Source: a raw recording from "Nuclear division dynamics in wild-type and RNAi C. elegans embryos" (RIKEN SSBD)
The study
A collection of 3D time-lapse recordings of early C. elegans embryos, either wild type or with one gene silenced by RNAi, made to measure nuclear division dynamics.

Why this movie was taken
It is one of the untreated wild-type (N2) recordings in the collection; it was not chosen for what it shows and may be uneventful. Imaging is label-free DIC, so there is no fluorescent marker; grey levels reflect optical relief, not the amount of any molecule. The six panels (three across, two down) are six focal planes of the same embryo, 3.5 µm apart, in reading order, not six embryos; a nucleus can pass from one panel to the next. Material between or beyond these planes may be missed or blurred. Which end of the series is nearer the objective is not stated. Anterior is not marked. Scale 0.158 µm per pixel. There are 180 frames, 40 s apart, from 0 to 119.3 min; time since fertilisation is not recorded. Each frame was shrunk and divided by its median brightness, so overall brightness changes are not informative. 27 frames are missing and black: gaps in the copy, not events.

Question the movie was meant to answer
When and where do nuclei divide in a wild-type early embryo, and how do they move and change over the two hours?

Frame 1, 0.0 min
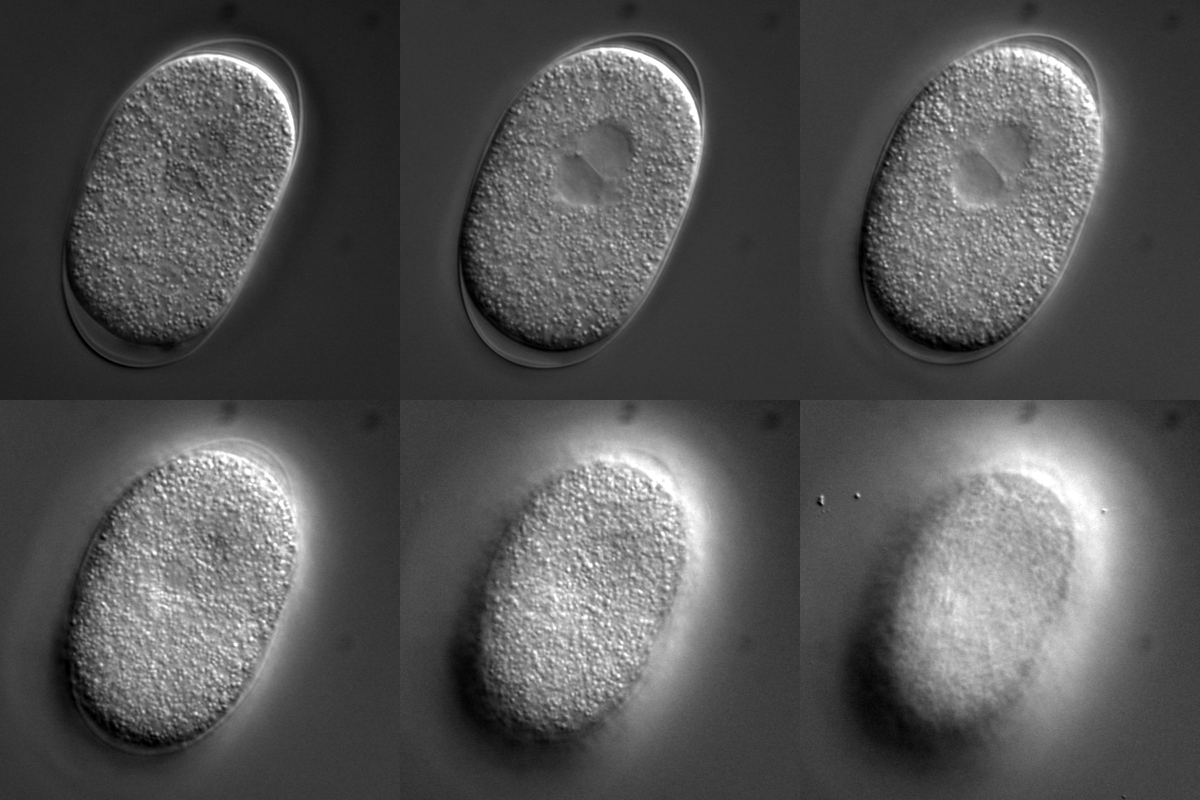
The system is a one-cell *C. elegans* embryo inside its eggshell, its cytoplasm packed with yolk granules and other organelles. In DIC these granules look rough, while nuclei exclude them and appear as smooth discs. From other work, the sperm brings the centrosomes and sets the posterior pole; PAR proteins then polarise the cortex. The maternal pronucleus migrates along microtubules to meet the paternal one, usually in the posterior half. Dynein-dependent forces then centre and rotate the pair, and an off-centre spindle divides the zygote into a larger AB and smaller P1, whose descendants keep different cell-cycle times. This recording follows that undisturbed programme as a wild-type reference for the RNAi embryos.

The zygote is now at pronuclear meeting, before the first mitosis: two large pronuclei press together along a flattened boundary, sharpest in the second and third planes, and no cleavage furrow is visible. Both still exclude granules, so their envelopes are probably largely intact. The pair lies somewhat nearer one pole, which would make that pole the likely posterior if centration is unfinished. Their boundary runs obliquely across the long axis; because centrosomes usually sit at its edges, rotation is probably incomplete. The first division should reveal the polarity.

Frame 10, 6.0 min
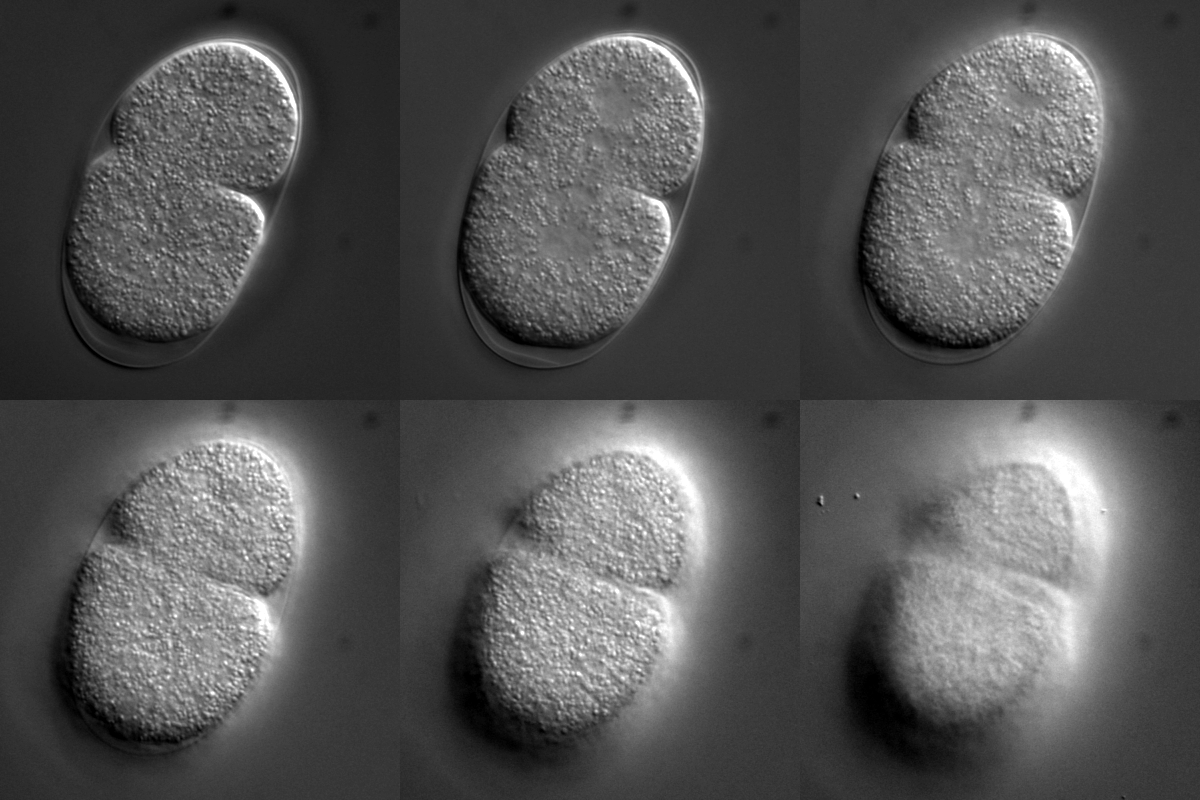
The zygote has finished centration and rotation, assembled its first spindle and is now completing an unequal cytokinesis. By 1.3 min the pronuclear pair had moved to the cell centre and its boundary had swung close to the long axis. This supports incomplete rotation at the start and probably reflects dynein pulling on centrosomal microtubules. The pronuclear outlines then faded around 2.0 min, presumably as the envelopes broke down, leaving a slender granule-poor spindle along that axis by 2.7 min.

Anaphase falls in a gap, but at 5.3 min an actomyosin furrow was already cutting in, deeper on one side. Such asymmetric ingression is known in wild-type zygotes. At 6.0 min the boundary spans the embryo in the deeper-numbered planes, while the middle of planes two and three still looks continuous, so closure there may be unfinished. Granule-free asters mark both cell centres. The smaller daughter lies at the pole where the pronuclei met, identifying it as probable P1 and posterior; the larger is AB.

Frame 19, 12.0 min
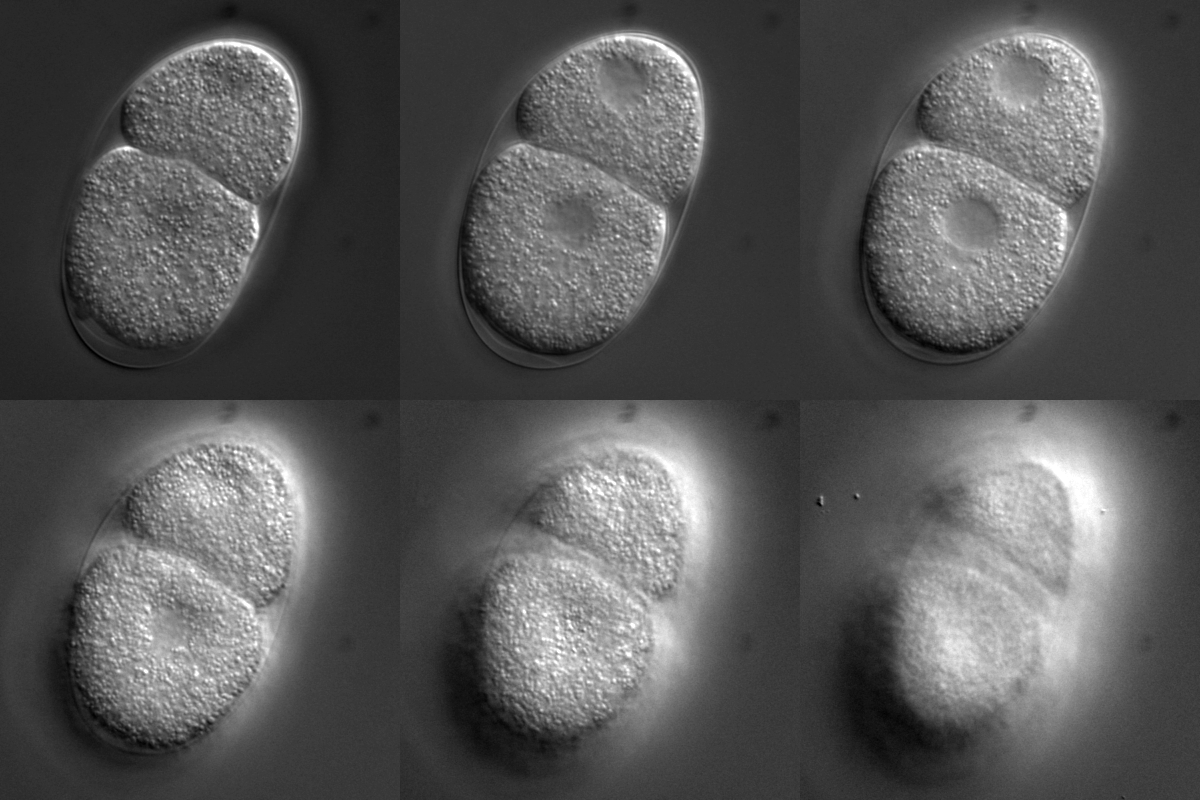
The embryo has finished its first cytokinesis, and AB and P1 have rebuilt their nuclei as they enter the second cell cycle. At 6.7 min the boundary could be traced across planes two and three, supporting the earlier reading that closure there was still incomplete at 6.0 min.

By 8.0 min AB held a small granule-free nucleus just behind the new boundary, apart from its smooth aster; P1 showed only an elongated clear zone, probably a flattened aster. Both nuclei were distinct by 10.0 min and have since enlarged, presumably as chromatin decondenses and nuclear import swells the resealed envelopes. In other work these cycles go straight into S phase, so DNA is probably replicating.

The AB nucleus has moved a few micrometres toward its cell's centre and from plane two to plane three, probably pulled by centrosomal microtubules. P1's remains near the posterior cortex. Neither cell shows a spindle, so the expected AB-first timing is still untested.

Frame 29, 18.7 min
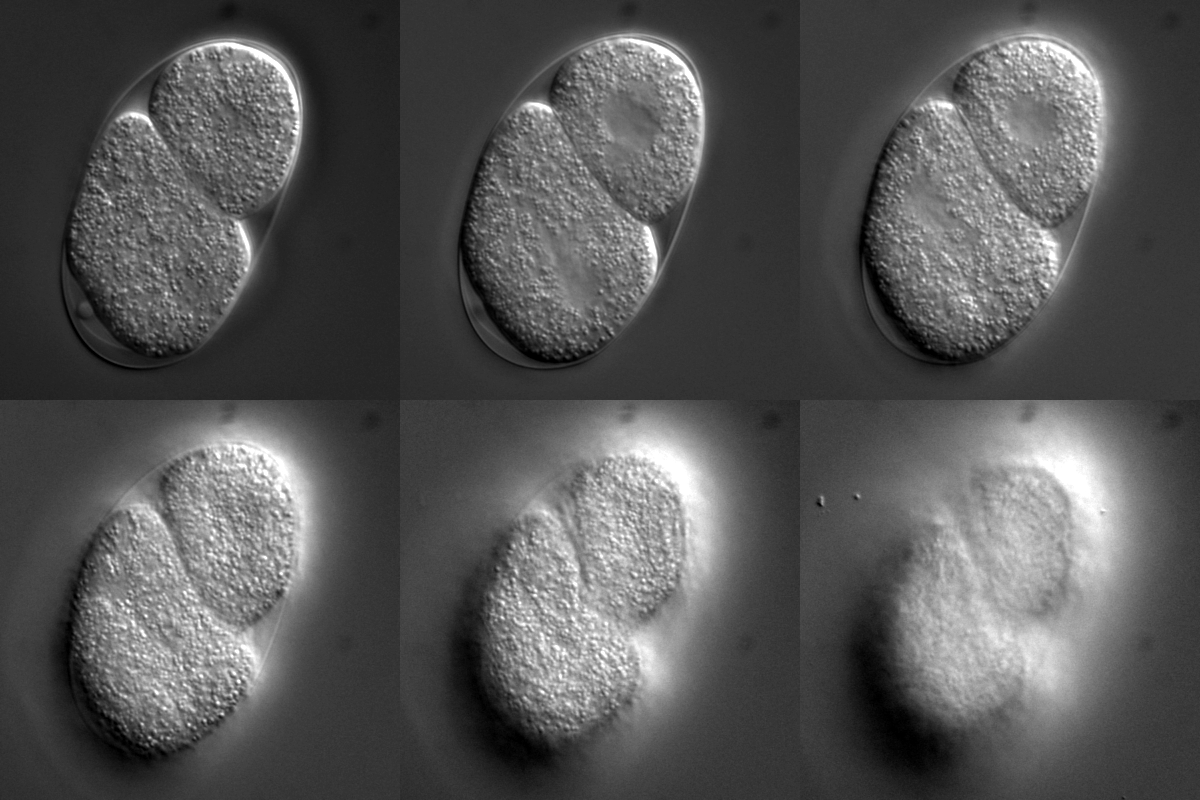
AB has entered mitosis ahead of P1, which supports the expected timing difference. Its nucleus was still smooth and round at 15.3 min, but had shrunk and become ragged by 16.7 min, probably marking envelope breakdown. P1's nucleus stayed round through 18.0 min, so P1 lags by more than a minute; its less crisp outline now suggests that it is entering mitosis. P1's nucleus has also moved away from the posterior cortex toward the cell centre, probably through centrosome-driven centration.

AB is now probably in anaphase: clear zones, likely the spindle poles, lie far apart near opposite ends in planes two and three, so the spindle is oblique and tilted in depth. AB was still nearly round at 18.0 min and stretched within the next 40 seconds, pushing one end posteriorly alongside P1 and tilting the cell boundary. In other work, chiral cortical flows skew the AB spindle by about 37° during division, against only a few degrees in P lineage cells [PMC7394549]; the eggshell probably also limits where the elongating cell can go, and DIC cannot separate the two. In other work, the daughter at this leading end becomes ABp and marks the future dorsal side. AB's cytokinesis is not yet evident.

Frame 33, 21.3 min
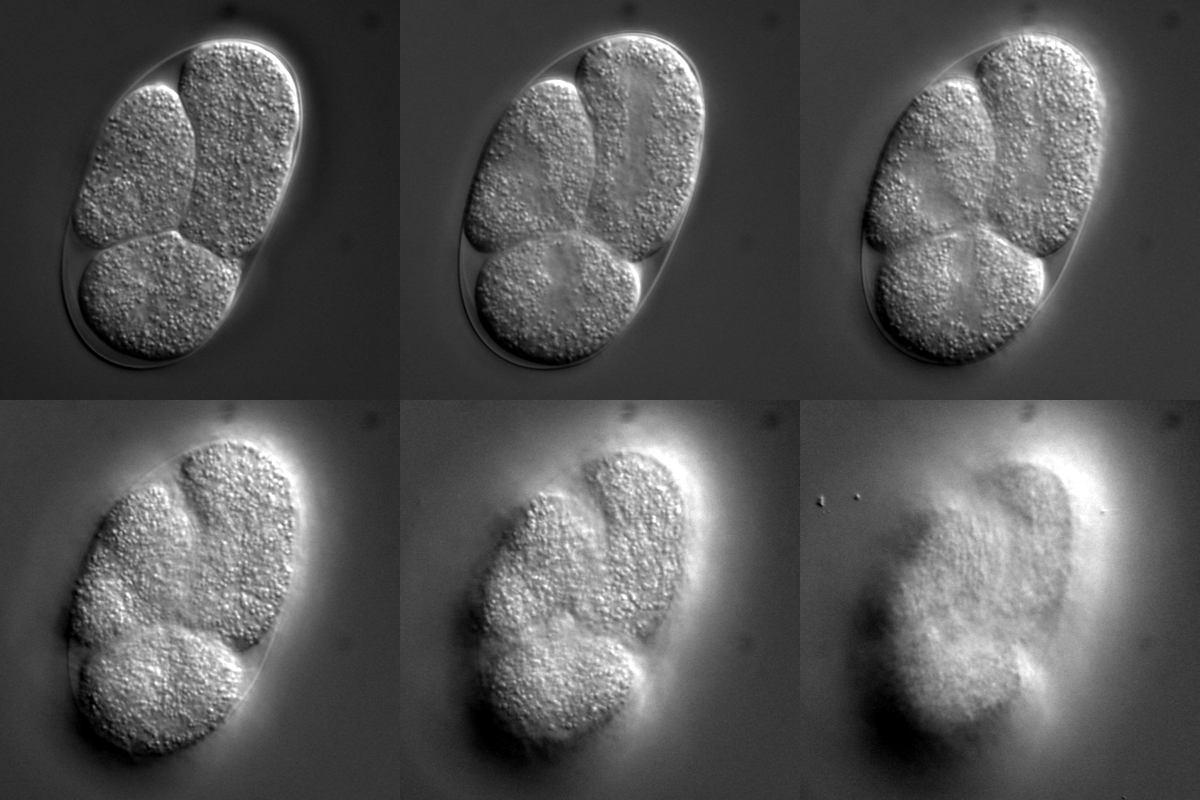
AB has completed an almost equal-looking cytokinesis, while P1 has assembled its spindle and is stretching, probably in anaphase. At 19.3 min a furrow indented AB first on the side away from P1. By 20.7 min the new boundary was extensive, but a granule-poor bridge, probably the spindle midzone, still seemed to join the daughters in plane two; by 21.3 min the boundary spans planes two and three. The daughter beside P1 is probably ABp and the anterior one ABa; neither yet shows a distinct round nucleus.

P1's residual nuclear area gave way to a slender, granule-poor spindle along its long axis by 20.7 min, confirming that it was entering mitosis. P1 has since extended anteriorly alongside ABp to reach ABa, but has no furrow, so it trails AB by at least two minutes. From other work, this orientation separates anterior EMS from posterior P2, partitioning fate determinants unequally; confinement by the eggshell probably packs the cells into the emerging rhombus.

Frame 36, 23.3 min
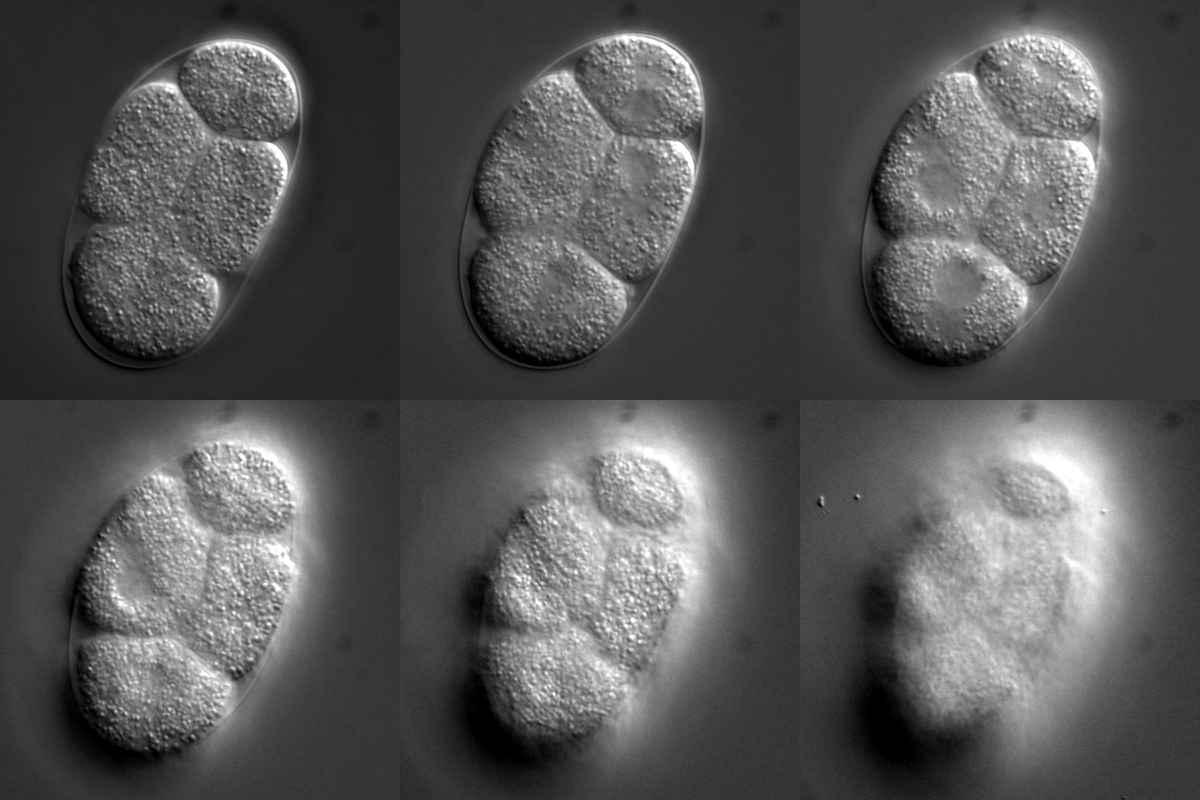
P1 has now divided, giving four cells: EMS beside probable ABp, and the smaller P2 at the posterior pole. P1 had no furrow at 21.3 min. By 22.0 min a furrow pinched it from both sides, although a granule-poor bridge, probably the spindle midzone, still crossed plane two; the boundary now spans planes one to five. P1's furrow therefore appeared about 2.7 min after AB's, consistent with its slower cell cycle.

ABa and ABp, which finished dividing earlier, now contain round, smooth nuclei, clearest in plane three, implying that envelopes have resealed and are expanding. EMS and P2 have only less distinct clear zones, some near their shared boundary, which could be young nuclei or asters.

EMS has pushed anteriorly alongside ABa while the eggshell confines all four cells, completing the rhombus. ABp touches P2 and ABa does not; in other work, P2's APX-1 signals through GLP-1/Notch at this contact to distinguish ABp from ABa.

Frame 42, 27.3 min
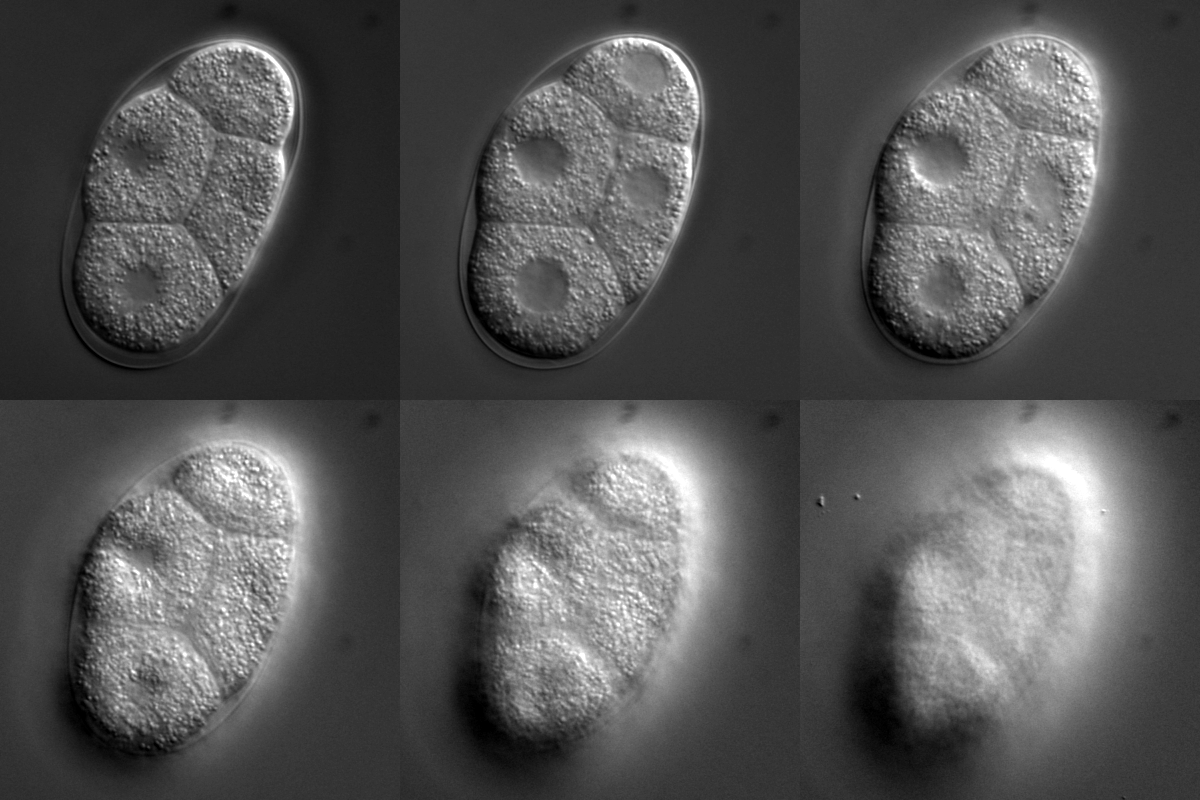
All four cells have entered interphase, rebuilding their nuclei and probably replicating DNA for the next division; none shows a spindle or furrow. ABa and ABp nuclei have enlarged into sharp discs, moving from near their shared boundary toward their cell centres and from plane three into planes one to three, probably through microtubule pulling on their centrosomes. EMS and P2, born later, had distinct nuclei by about 25.3–26.0 min. EMS's lies where its clear zone was at 23.3 min, so that zone was probably the young nucleus. P2's now lies farther from EMS, near the outer posterior cortex.

The cells have also pressed together: rounded shoulders and notches at 23.3 min have given way to straighter shared boundaries, and P2 has spread across ABp and EMS. Relaxation after cytokinesis, cadherin-based adhesion and eggshell confinement could all contribute. In other work, P2's broad contact with EMS allows Wnt and MES-1/SRC-1 signalling to induce endoderm; DIC cannot show that signal.

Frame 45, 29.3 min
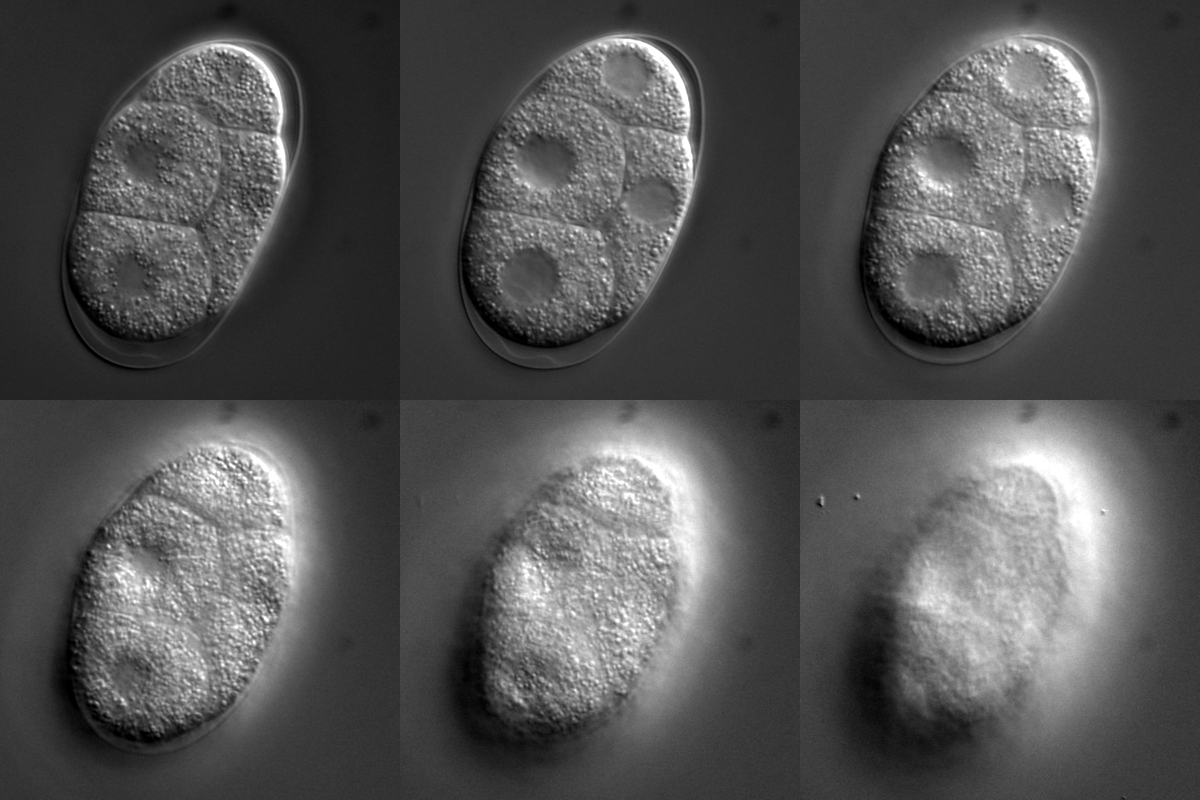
The four cells remain in interphase or early prophase, with round, smooth nuclei and no spindle or furrow, while they settle into broader contacts. P2 spreads further along ABp's outer surface and EMS extends further anteriorly alongside ABa, so the notches at both outer junctions flatten. ABa's rounded boundary with EMS also straightens, mainly by 28.7 min. This continued compaction supports a role for adhesion and cortical tension. The cells' mass has meanwhile pulled back from both ends of the eggshell: the anterior fluid space widens, and a new gap opens around P2 at the posterior end by 28.7 min. Cells that were only expanding into free space would not do this, so the mass is probably rounding up under its own tension, with the shell not pressing on either end now.

EMS's nucleus moves anteriorly toward its cell's centre by about a third of its diameter, probably drawn by centrosomal microtubules. The ABa and P2 nuclei also shift, but largely with their reshaping cells, so active nuclear transport is less certain there. ABp's nucleus barely moves, and AB's daughters show no visible lead yet into the next mitosis.

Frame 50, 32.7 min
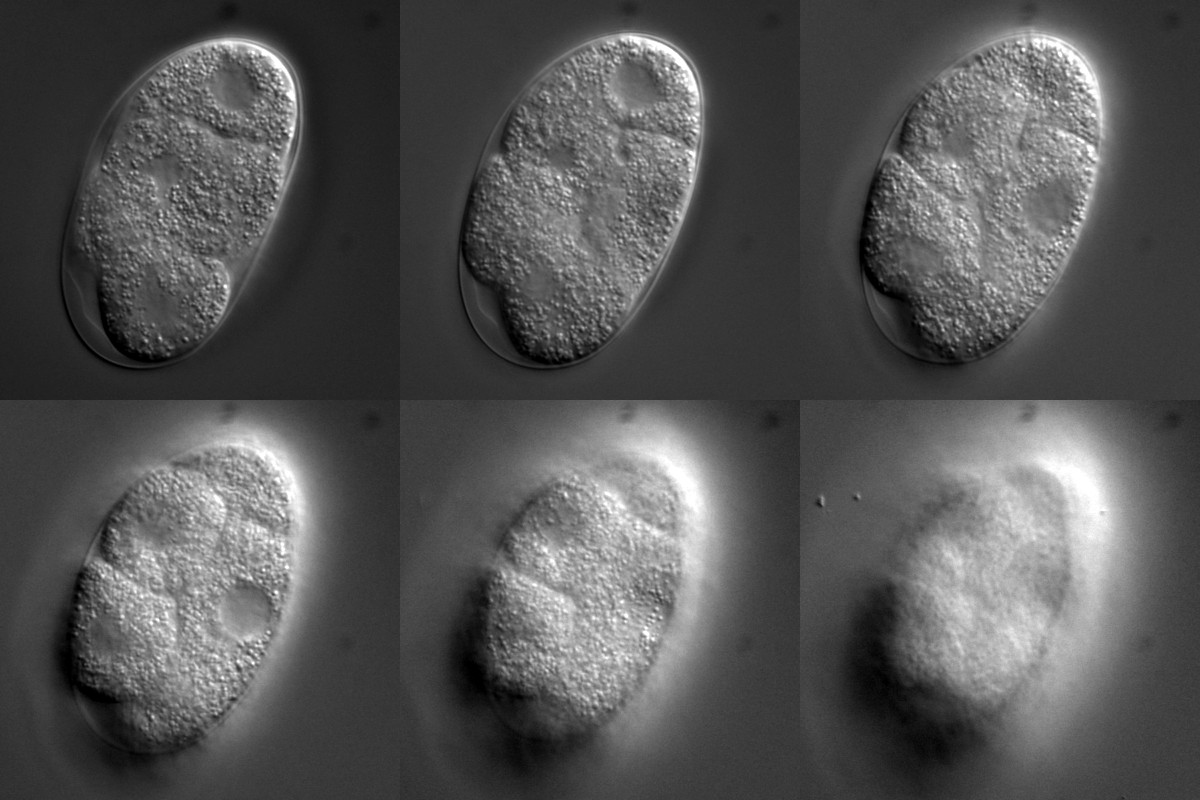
ABa and ABp have entered mitosis together and are cleaving, while EMS and P2 keep intact, round nuclei. Both AB nuclei shrink and become ragged between 30.7 and 31.3 min, probably at envelope breakdown. By 32.0 min their cells extend into deeper planes, probably as anaphase spindles elongate through depth. Now paired granule-poor zones, probably spindle poles or re-forming nuclei, sit in plane one and planes three to five. Notches cut into ABa, but closure is not clear.

The shallow members of both pairs lie anterior to the deep ones. In other work, an actomyosin-driven chiral skew moves ABal and ABpl anterior to ABar and ABpr, fixing left-right asymmetry; plane one is therefore probably on the left side.

The stretched cells refill the fluid space at the anterior end, so the shell probably constrains them again. EMS's nucleus has shifted deeper and P2's shallower, probably partly through this displacement; neither cell shows a spindle, supporting their slower cycles.

